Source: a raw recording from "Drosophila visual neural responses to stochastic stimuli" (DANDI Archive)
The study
The authors image neurons of the motion-detection circuit in the optic lobe of living Drosophila by two-photon microscopy during visual stimulation. They alter ion channel expression in single cell types to ask how the timing of excitatory and inhibitory inputs sets the speed tuning of motion detection.

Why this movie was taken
It is one of many recordings from control and manipulated flies, made to measure responses of individual cell types to visual stimuli. This female carries RNAi against a nicotinic acetylcholine receptor in Mi1, a medulla neuron that excites T4. Mi1 expresses GCaMP6f (excited at 930 nm; shown in grey, brighter when calcium rises). One panel, 195 frames, 0 to 59.69 s from the clip start, about 0.31 s apart; each averages 4 raw frames (stated rate 13 Hz; the header's 3 Hz is taken to be an error). This is an excerpt (raw frames 8689-9468 of 11576), so averaging hides faster changes. Stimulus content and times, and scale, are not stored. Stored frames appear already motion-corrected; 536 raw frames shifted by over 8 px were moved back, so black margins and jumps can be artefacts. Contrast is fixed, with 1 px smoothing; bleaching is uncorrected. Horizontal stripes or uniform flicker are probably stray stimulus light.

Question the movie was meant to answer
Does Mi1 fluorescence change during the visual session in this RNAi fly, and if so where and with what time course?

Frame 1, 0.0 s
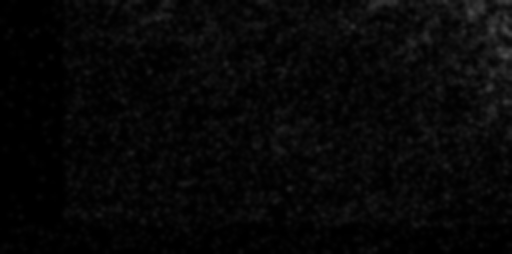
Mi1 is a columnar neuron of the fly medulla, with one cell per visual column. It arborises in medulla layers M1 and M5 and sends its axon terminal to M9-M10, where it excites T4 dendrites with acetylcholine. In other work, Mi1 depolarises to brightening: light hyperpolarises L1, L1 releases less glutamate, and inhibition through glutamate-gated chloride channels is relieved. That route is not the only one, because Mi1 keeps its ON responses when the channel is lost from Mi1 alone, and GABAergic inhibition also contributes (PMC6845231). Mi1 also receives cholinergic input, for example from L5, and the RNAi here should weaken one nicotinic receptor that reads such input. The experiment therefore asks whether Mi1 calcium still follows visual stimuli, and whether its timing changes. GCaMP6f reports calcium with delays of tenths of a second, so it gives only a slowed view of voltage.

At this moment Mi1 shows little detectable calcium signal. GCaMP6f is faint and grainy over most of the field, with a slightly brighter, patchy region confined to one corner, probably Mi1 neurites in or near the focal plane. No repeating columns or layers can be made out. The dimness could mean low resting calcium, weak expression, or neuropil displaced out of the imaged area by movement; one frame cannot separate these, nor show any effect of the knockdown.

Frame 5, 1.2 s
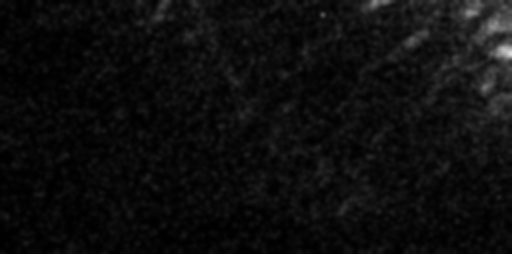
Mi1 neurites are coming into view, most likely because the tissue is settling back into the focal plane, although a calcium rise may be adding to the signal. The patchy corner region resolves into compact bright swellings, and by 1.2 s thin processes run obliquely and roughly parallel to one another, one of them with an elongated swelling. That arrangement fits columnar Mi1 axons with their layer arbors, though the layer cannot be identified.

GCaMP6f brightens by 0.6 s, eases slightly at 0.9 s and is strongest at 1.2 s. A calcium rise could occur at this speed, but the dimmer frames at 0.0 and 0.9 s are also those with shifted margins, and fine structure sharpens as the signal grows, which favours movement. The first frame's dimness was therefore probably partly displacement rather than low resting calcium alone. No visual response, or knockdown effect, can be claimed yet.

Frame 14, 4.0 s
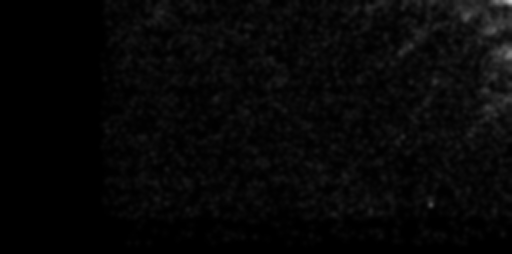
Mi1 neurites keep changing brightness over this interval, and they end by changing in opposite directions. The brightest swelling keeps its place among its neighbours while its GCaMP6f signal falls from 1.2 to 2.2 s, flickers, is low at 2.8 s, recovers at 3.4 s and is low again at 4.0 s. Changes of a few tenths of a second that also blur the oblique process beside it are probably movement, although small calcium changes could be hidden within them.

A profile at the edge of the arbor region doubles its signal between 3.1 and 3.4 s and is still bright at 3.7 s. The outermost oblique process stays visible until then and is almost gone by 4.0 s. These columns could be coming into and leaving the focal plane, or one could be gaining calcium as another loses it; a single exchange cannot tell which.

The earlier link between dimness and shifted margins now looks too simple: the edge profile and the outer process are both bright at 3.4 s despite a wide margin. No visual response can be claimed yet.

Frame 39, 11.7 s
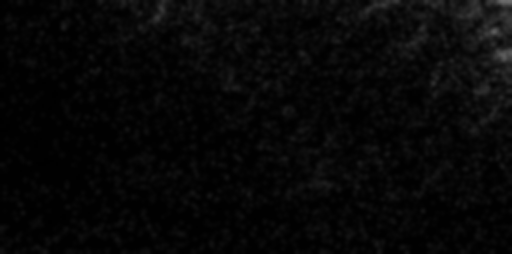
Mi1 neurites switch between two sets over this interval, as different columns or depths would if they took turns. The edge profile and the swellings beside it brighten to a peak at 4.6-4.9 s and then decline through 6.8 s, with a brief partial recovery at 8.0 s, when a curved process and an oblique branch are also sharp. By 8.6 s the swellings are at their dimmest. From 4.0 to 8.9 s the outermost oblique process is nearly invisible.

At 9.2 s that outer process returns together with a row of faint neurites well away from the arbor, and both persist to 11.7 s while the edge profile stays dim. The same faint neurites were present in the opening seconds, so this is a return rather than new structures emerging. The brain could have moved back to an earlier depth, or the outer Mi1 columns could have regained calcium; the sustained, step-like return is unlike the brief flicker that comes with movement.

Without stimulus times, neither set can yet be called visually driven. The bright edge profile at 5.2 s, despite a wide margin, further weakens the early link between margins and dimness.

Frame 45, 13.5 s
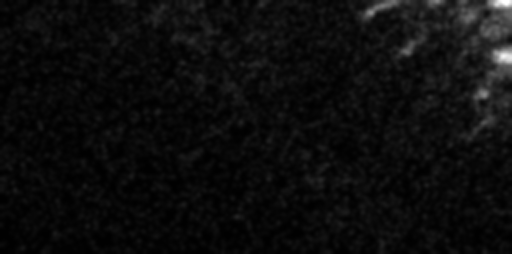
Mi1 neurites brighten together at 13.5 s, after a brief loss of signal. The arbor swellings and the outer processes fade through 12.0 s and are barely detectable at 12.3 s, reappear at 12.6 s, and change modestly until 13.2 s. A dip this brief, with the outlines lost as well, is probably movement. By 13.5 s the main swelling and the edge profile have roughly doubled, and a smaller swelling and several oblique processes are also much brighter and sharper.

Simultaneous gain across many neurites within about 0.3 s is what a shared Mi1 depolarisation could produce, and GCaMP6f is fast enough to report it. The faint process far from the arbor stays visible from 12.6 to 13.5 s rather than fading, so no neurite clearly changes the other way. Steadier tissue within the averaged frames would also sharpen the processes, so movement may contribute. A decay of the swellings with their outlines unchanged would favour calcium. Neither a visual response nor a receptor-knockdown effect can yet be claimed.

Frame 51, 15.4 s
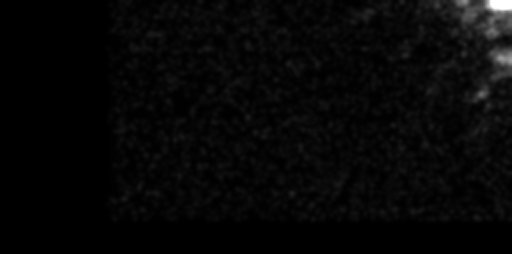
Mi1 columns hand over from one set to another: the outer neurites go dark as the edge profile and main swelling stay bright, much as happened about 10 s earlier. The main swelling dims at 13.8 s and recovers by 14.2 s, while the oblique process below it blurs, so movement probably shapes that flicker. The two outer oblique processes and the faint far neurites then fade by 14.5-14.8 s, and the edge profile rises steeply to a peak at 15.1 s, with a further dip at 15.4 s.

At 15.1 s the main swelling is also at a peak, a strand joining it to its smaller neighbour stands out, and a curved process appears, in the same place as at 8.0 s. By 15.4 s the curved process is almost gone and the main swelling has dimmed.

The handover could be the brain changing depth, and the field also shifts sideways by 14.5 s. But in a control fly of the same study, Mi1 columns also take turns on a cycle of about 10 s while the tissue hardly moves. Opposite changes in different neurites are therefore not evidence for depth by themselves, and differing column activity becomes a serious explanation.

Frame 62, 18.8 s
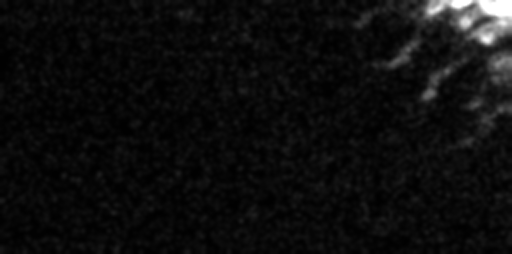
Mi1 columns at the edge of the arbor stay bright through this interval while the outermost process and the faint neurites far from the arbor stay dark, and a further brightening follows at 18.8 s. The main swelling peaks near 16.0 s, while the nearer oblique processes are only beginning to show. From 17.2 to 18.2 s the swellings and two nearest processes largely keep their arrangement. They dim together at 17.5 s and partly recover, as a small shared calcium change might produce, but this is no larger than the earlier flicker.

By 18.8 s several arbor swellings and the oblique processes are at their brightest of the interval, and a branch appears below, yet the main swelling is dimmer and more diffuse than at 16.0 s. A calcium rise in some columns and not others, or a change of depth, could each do this; the diffuse main swelling and slightly altered outlines suggest at least some movement. The roughly parallel, spaced processes running from the arbor are probably Mi1 axons of neighbouring columns. No visual response or knockdown effect is established.

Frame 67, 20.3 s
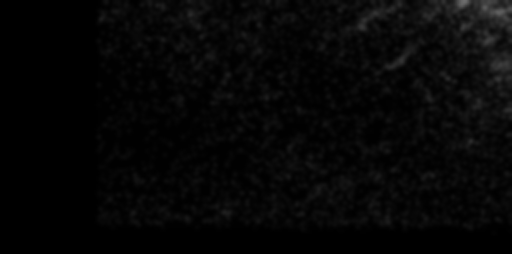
Mi1 columns exchange activity or focus again: the arbor loses signal from 19.1 s while the outer neurites begin to return. The arbor's GCaMP6f signal drops sharply by 19.4 s, partly recovers at 19.7 s, and is weakest at 20.3 s. GCaMP6f can decay over several tenths of a second, so the first drop alone would fit calcium being cleared after a Mi1 depolarisation.

The individual processes do not fade together, however. The one ending in a swelling blurs by 19.4 s and is lost by 20.3 s, and the lower branches also disappear. The farthest process instead becomes clearer at 19.7-20.0 s, together with the row of faint neurites far from the arbor, about 10 s after the same neurites appeared at 9.2 s. Its neighbour changes from a bent to a straighter outline and is still thin and sharp at 20.3 s.

One shared calcium decay would not do this, but columns with opposite timing would, and the repeat after about 10 s hints at something periodic, such as the stimulus. The dip of nearly all neurites at 20.3 s, and the straightened outline, are more likely movement. No knockdown effect can be read from it.

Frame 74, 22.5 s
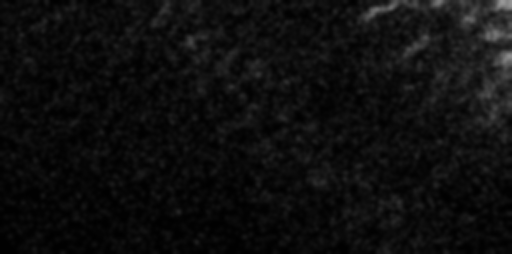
The outer Mi1 neurites keep returning, and by 22.2-22.5 s the outermost process and the faint neurites far from the arbor are clearly bright again. A short swelling at the lower edge of the arbor appears at 20.6 s and persists at 20.9 s, as the nearer oblique process blurs. By 21.5 s that swelling is diffuse, and the oblique processes are faintly visible again.

From 21.5 to 22.5 s the Mi1 neurites keep a steadier arrangement, so this stretch is a fairer test for calcium. The brightest arbor swelling gains GCaMP6f signal modestly, whereas the farther process doubles and becomes a sharp line by 22.5 s. The nearer process is thin at 21.8 s but broader by 22.2 s, a change of outline that points to some movement. A slow calcium rise in the outer columns is a good explanation for the farther process, because it strengthens in place while the arbor holds its position. No visual response or knockdown effect is established.

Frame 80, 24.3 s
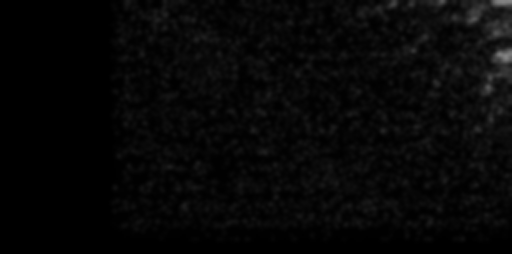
Mi1 neurites brighten together for about a second, a good candidate for a shared calcium rise, and the outer ones then go dark. The main arbor swelling gains GCaMP6f signal from 22.5 to 23.1 s, stays bright at 23.4 s and falls back by 23.7 s with its position nearly unchanged. The outermost process, the edge profile and the other arbor swellings rise and fall with it, by about 1.3- to 1.8-fold, so the event is not confined to one column. A thin branch below the main swelling appears at 23.1 s and is sharp at 23.4 s. The gain continues through frames at two lateral positions, so sideways movement alone does not explain it, though a change of depth could.

The branch is indistinct at 23.7 s, yet a bead in its place is clear again at 24.3 s without a matching rise in the swelling, so some movement is superimposed. By 24.3 s both oblique processes and the faint far neurites have almost vanished while the main swelling persists. The outer neurites have now switched off near 4, 14.5 and 24.3 s, a spacing that favours a periodic drive over random drift. Without stimulus times, no visual response or knockdown effect can be claimed.

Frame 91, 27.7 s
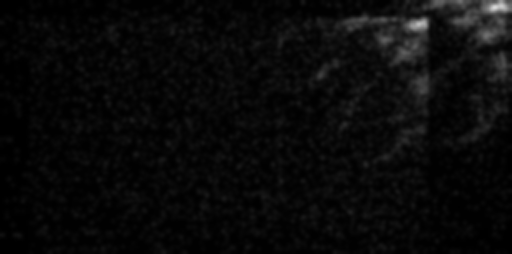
The Mi1 edge profile becomes the brightest structure again, 10 s after it last took over, while the outermost process and the faint neurites far from the arbor stay dark. It rises by 24.9 s and keeps gaining to 27.4 s, apart from brief dips. The main swelling stays lower than in the previous seconds. Meanwhile the branch below changes from a bead to a longer strand and then, at 25.5 s, to a hook, which points to some movement.

The nearer oblique process sharpens at 25.8 s, is lost with the main swelling at 26.5 s, and returns with it and a clearer lower branch at 27.1 s; by 27.4 s the arbor swellings and this process have brightened further. A shared Mi1 calcium rise could do this, but the preceding dip, with the outlines lost, is more likely movement.

The apparent second arbor at 27.7 s is the same neurites averaged at two positions a fixed distance apart, not newly active columns, so this frame's brightness cannot be read as calcium. The knockdown's effect remains untested.

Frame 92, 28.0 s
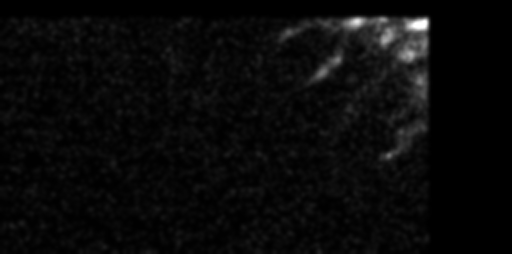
Some Mi1 columns brighten at 28.0 s while others do not, so steadier tissue alone is a poor explanation. The apparent second arbor of 27.7 s is gone 0.3 s later, and the neurites have the same arrangement as before it, only drawn in a shifted position. That jump comes from how the frames were realigned and is not movement of the brain. Because 27.7 s was a diluted average, the fair comparison is with 27.4 s.

Against 27.4 s, the nearer oblique process, the outermost process and a swelling at the arbor edge gain about 1.5-fold, and the farther process can be followed back to that swelling. The main swelling, the very bright edge profile and the branch below do not gain, and the lower branch shortens to a strand ending in a bead. A calcium rise confined to some columns would produce this mixture; a change of depth could too. Only a rise or decay while the neurites keep their outlines would separate them. The knockdown's effect remains unreadable.

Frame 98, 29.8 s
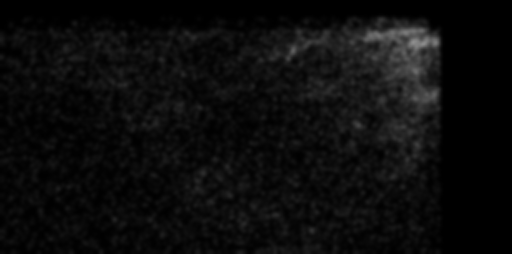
Mi1 neurites first lose GCaMP6f signal together and then, at 29.5 s, the outer columns switch on abruptly. The arbor swellings and oblique processes are bright at 28.0 and 28.3 s, drop by 28.6 s and are low at 28.9 s, while the swellings and the nearer process hold their places. Calcium clearance after a Mi1 depolarisation could take this course. The lower branch fades by 28.3 s, just as a thin process emerges between it and the arbor, and that process is lost by 28.6 s, so movement in depth may also contribute.

Between 29.2 and 29.5 s the row of faint neurites far from the arbor, the outermost process and a haze around the arbor brighten in one step, the neurites nearly doubling. The gain is much larger over Mi1 neurites and the surrounding neuropil than in the emptiest part of the field, so stray stimulus light can account for only a small part. These are the neurites that also switched on near 9 and 19.7 s, so the step keeps an interval of about 10 s and fits a Mi1 calcium rise driven by something periodic.

By 29.8 s the arbor is a diffuse haze in a shifted field, fitting motion within the average. The knockdown's effect remains unreadable.

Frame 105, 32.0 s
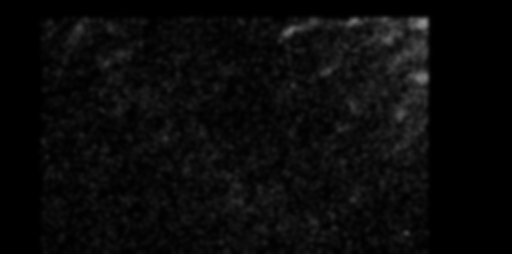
The outer Mi1 columns stay switched on through this interval, beneath a faster flicker that is mostly tissue movement. From 30.2 to 32.0 s the farther process and the row of faint neurites keep the signal they gained at 29.5 s. The arbor haze of 29.8 s resolves into compact swellings by 30.2 s, supporting motion within that average. The swellings and oblique processes dim at 30.5 s and recover by 30.8 s while losing their outlines, which fits movement better than calcium.

The main swelling alternates between brighter and dimmer frames from 30.2 to 31.4 s, and the branch below changes from a faint strand to a bright bead at 31.4 s. A local calcium rise is possible there, but the changed shape suggests some movement. At 31.7 s two overlapping field edges accompany renewed blur.

By 32.0 s the farther process is thin and sharp and the faint neurites far from the arbor are easier to resolve, because the tissue is steadier rather than because they have just appeared. The sustained signal across such spread-out neurites fits shared activity of these columns better than a brief shift. No visual response or knockdown effect is established.

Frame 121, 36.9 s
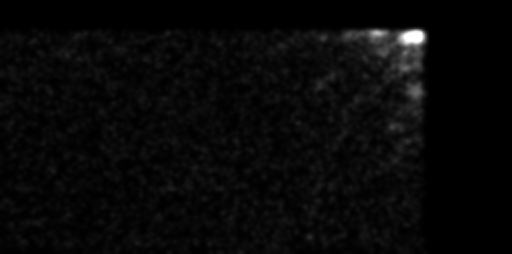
Mi1 columns hand over again: the outer neurites fall silent between 33.8 and 34.5 s and the edge profile takes over. Until 33.8 s the farther oblique process stays sharp and the faint neurites persist far from the arbor. At 34.2 s the main swelling brightens sharply and the edge profile begins to rise; by 34.5 s the farther process has almost vanished. The edge profile stays near or at the display maximum from 35.1 to 36.9 s, with a smaller profile beside it, while the main swelling declines from 34.2 s onward.

The same exchange occurred near 4, 14.5 and 24.5 s, so it keeps a period of about 10 s. A brain drifting at random through the focal plane would not be expected to keep such time. Columns seeing different parts of a repeating stimulus would, and in a control fly of the same study Mi1 columns alternate on a similar cycle without visible movement. Movement locked to the stimulus remains possible.

The main swelling fades while the edge profile holds, so the plateau is not one shared time course, and clipping hides the profile's peak. No knockdown effect is established.

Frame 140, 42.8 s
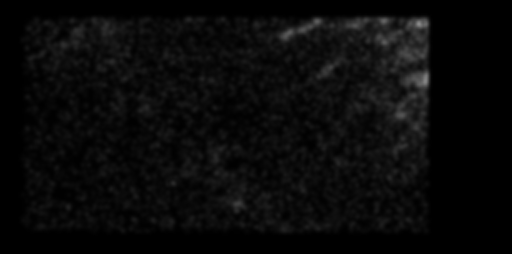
The edge profile's plateau ends and the outer Mi1 columns come back, 10 s after they last did. The profile dips at 37.5 s, regains its brightness and is clipped again at 38.8 and 39.1 s, when the arbor swellings also brighten and beads and an oblique process emerge below them; a shared calcium rise could add to that gain. It falls by 39.4 s, and by 40.0 s almost all of this has gone. GCaMP6f could decay within that time, and the field is hardly displaced, so sideways movement alone is an unlikely cause.

From 40.3 s the farther oblique process strengthens and the faint neurites far from the arbor reappear, while the edge profile regains only moderate signal and then dims. After a brief dip at 41.5 s, both outer processes are sharp at 42.8 s and a faint spot lies far from the arbor, as at 32.0-33.5 s. Return to the same depth could do this, but the regular interval favours columns switching on together under a repeating drive. No stimulus times are stored, so a visual response remains an inference, and no knockdown effect is established.

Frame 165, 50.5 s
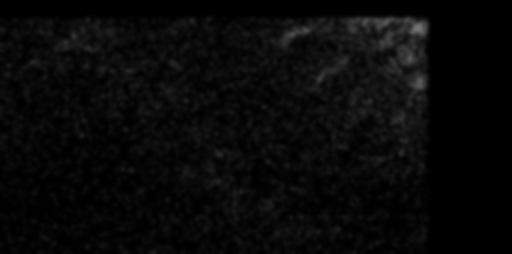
Mi1 columns go through another full cycle between two recurring arrangements. At 44.0 s the neurites are blurred and the outer ones still visible; by 44.3 s the main swelling and edge profile have more than doubled, within about 0.3 s. The outer process keeps its signal until 44.6 s and has faded by 45.2 s, with the faint far neurites. Beads reappear below the arbor, much as at 38.8 s. The bright swellings persist to 46.5 s and dim from 47.1 s, and long thin processes can be followed toward the arbor at 46.8 s. Signal is low and diffuse at 48.0-48.6 s, partly recovers at 49.2 s, and by 50.2-50.5 s the outer processes and faint far neurites are back while the edge profile is dim.

The exchange again falls about 10 s after the previous one. Opposite activity in different columns would alternate this way: in other work Mi1 has an antagonistic surround, so light exciting some columns can suppress others, and a patterned stimulus could reach columns in turn. The faint far neurites keep the same layout each time they return, which fits signal switching in fixed structures better than a new depth. Movement still blurs individual frames. No knockdown effect is established.

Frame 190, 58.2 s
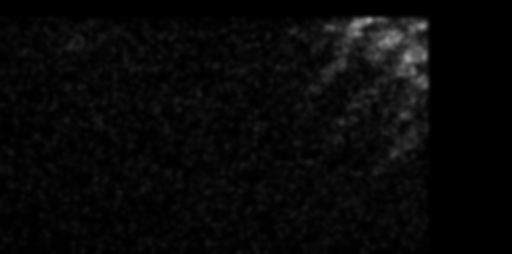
The outer Mi1 columns stay on until about 54 s, the edge profile then takes over briefly, and the whole arbor later dims and recovers. From 51.4 to 54.2 s the farther oblique process, the main swelling and spots far from the arbor are visible together. At 54.5 s the edge profile jumps and clips while the farther process and far spots fade, keeping the 10 s interval of the earlier exchanges. This plateau is short: the profile has fallen by 55.1 s.

Signal then drops across the arbor and is weakest at 56.6-56.9 s, partly in a shifted field, so much of that loss is probably movement. From 57.2 s it recovers. By 57.8 s several arbor swellings, the oblique processes and a lower branch are sharp, and at 58.2 s the same neurites are blurred in a similar arrangement, with little change in total signal. Several columns have therefore gained together while the faint far neurites remain dark, which a Mi1 calcium rise or a return to focus could each produce. No knockdown effect is established.

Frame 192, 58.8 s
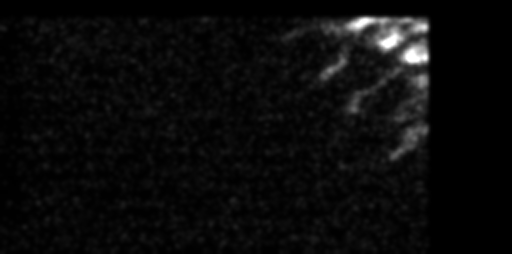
Mi1 neurites brighten together within about 0.3 s, one of the movie's better candidates for a shared calcium rise, although a return to focus could also produce it. From 58.2 to 58.5 s the hazy arbor mainly sharpens into compact swellings with little overall gain, as steadier tissue would do. By 58.8 s the brightest swellings have more than doubled and reach the display maximum, and the oblique processes and lower branch nearly double or more in nearly the same places. Sideways blur only spreads signal, so steadying in the plane alone would not readily explain so large a gain. The dark background stays low, which argues against stray stimulus light, and the faint neurites far from the arbor stay dark, so the gain belongs to one group of columns.

A Mi1 depolarisation could raise GCaMP6f this fast. However, one process now shows a bent end and a faint outer strand emerges, so some axial movement remains plausible. Without stimulus times, no visual response or knockdown effect is established.

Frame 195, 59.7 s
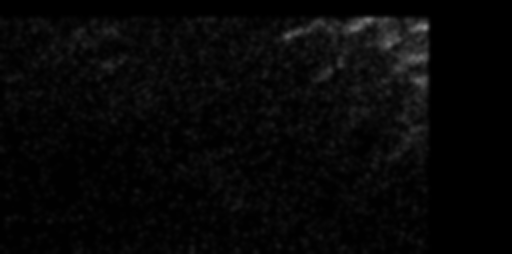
Mi1 arbor swellings lose most of their GCaMP6f signal within about 0.6 s, nearly in place, as calcium clearance after a depolarisation would. They are still clipped at 59.1 s, drop sharply by 59.4 s and are faint at 59.7 s, roughly halving with each frame. That rate is close to GCaMP6f's own calcium release, about 2.3 per second in vitro (PMC6079023), so this decay supports the 58.8 s brightening as a calcium candidate.

The neurites do not all fall together. The process with the bent end breaks up by 59.1 s while its neighbour stays sharp, which suggests some movement. The outer strand that was emerging at 58.8 s is clearer by 59.7 s, and faint patches appear far from the arbor. These are the outer neurites that have switched on near 9, 19.7, 29.5, 40.3 and 50.2 s, so their return now is on time for a 10 s cycle.

The excerpt therefore ends with the arbor dimming as the outer columns come back, under a faster flicker from movement. The regular cycle suggests that Mi1 still follows a repeating stimulus, but without stimulus times this is an inference, and the receptor knockdown's effect cannot be judged from it.

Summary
Mi1 neurons carry brightness signals through single medulla columns and, in other work, excite T4 dendrites with acetylcholine. Here GCaMP6f reports Mi1 calcium while RNAi targets one nicotinic receptor subunit.

Bright arbor swellings give rise to oblique, roughly parallel processes, probably axons of neighbouring columns, and a fainter row of neurites lies far from the arbor, probably another Mi1 layer. Two time scales run through the clip. A slow cycle of about 10 s repeats six times: the outermost process and the faint row are bright for roughly the first half (near 0-4, 9-14, 20-24, 29.5-34, 40-44 and 50-54 s). They dim as a profile at the arbor edge brightens. A faster flicker of tenths of a second blurs outlines and is mostly movement. Some abrupt gains, at 18.8, 23.1, 28.0 and 58.8 s, involve several swellings and processes together. The jump in position at 28.0 s, and the doubled arbor at 27.7 s, come from realignment of the frames.

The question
The movie answers this largely. Mi1 fluorescence changes on a cycle of about 10 s (if the 13 Hz rate is right). The outermost process averages about 2.5 times more signal in its bright half-cycle, and the edge profile changes in the opposite phase, both in all six cycles. The faint row keeps the same layout in both halves at about a third of the structural signal in the dim half, and sideways displacement of the field does not change either level. Signal switching in fixed neurites, and so calcium, is therefore the better explanation, although movement in depth locked to the stimulus cannot be excluded. The control fly also shows a 10 s cycle with columns out of phase, while its tissue moves very little; two other knockdown flies show it more weakly. Stimulus times are not stored, so the visual drive is inferred from this regularity. The knocked-down Mi1 is probably still visually responsive. Whether its amplitude or timing is altered cannot be judged from single flies with different fields of view and this much movement.

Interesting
First, the cycle matches a common protocol: other Mi1 studies used 5 s bright and 5 s dark full-field flashes, a 10 s epoch (PMC13211874). Here, however, columns alternate rather than brighten together. A patterned stimulus, or suppression by the Mi1 surround, could do this. I am fairly confident of the cycle, less so of its cause; stimulus timestamps would settle it.

Second, the edge profile greatly outshines its neighbours in its half of the cycle, as at 35.1-39.1 s. It could be a strongly expressing cell, a thick neurite or a strongly driven column. Confidence in any one is low. Volumetric imaging with a calcium-insensitive red marker would separate structure and depth from calcium.

Third, the 58.8 s rise ends with a decay close to GCaMP6f's own rate, with the swellings nearly in place. It is among the best single calcium transients, but it appears once with this pattern, so spontaneous activity or depth remains possible. Repeated, time-stamped flashes with depth tracking, in knockdown and control flies, would show whether it is visually locked and whether the receptor alters it.

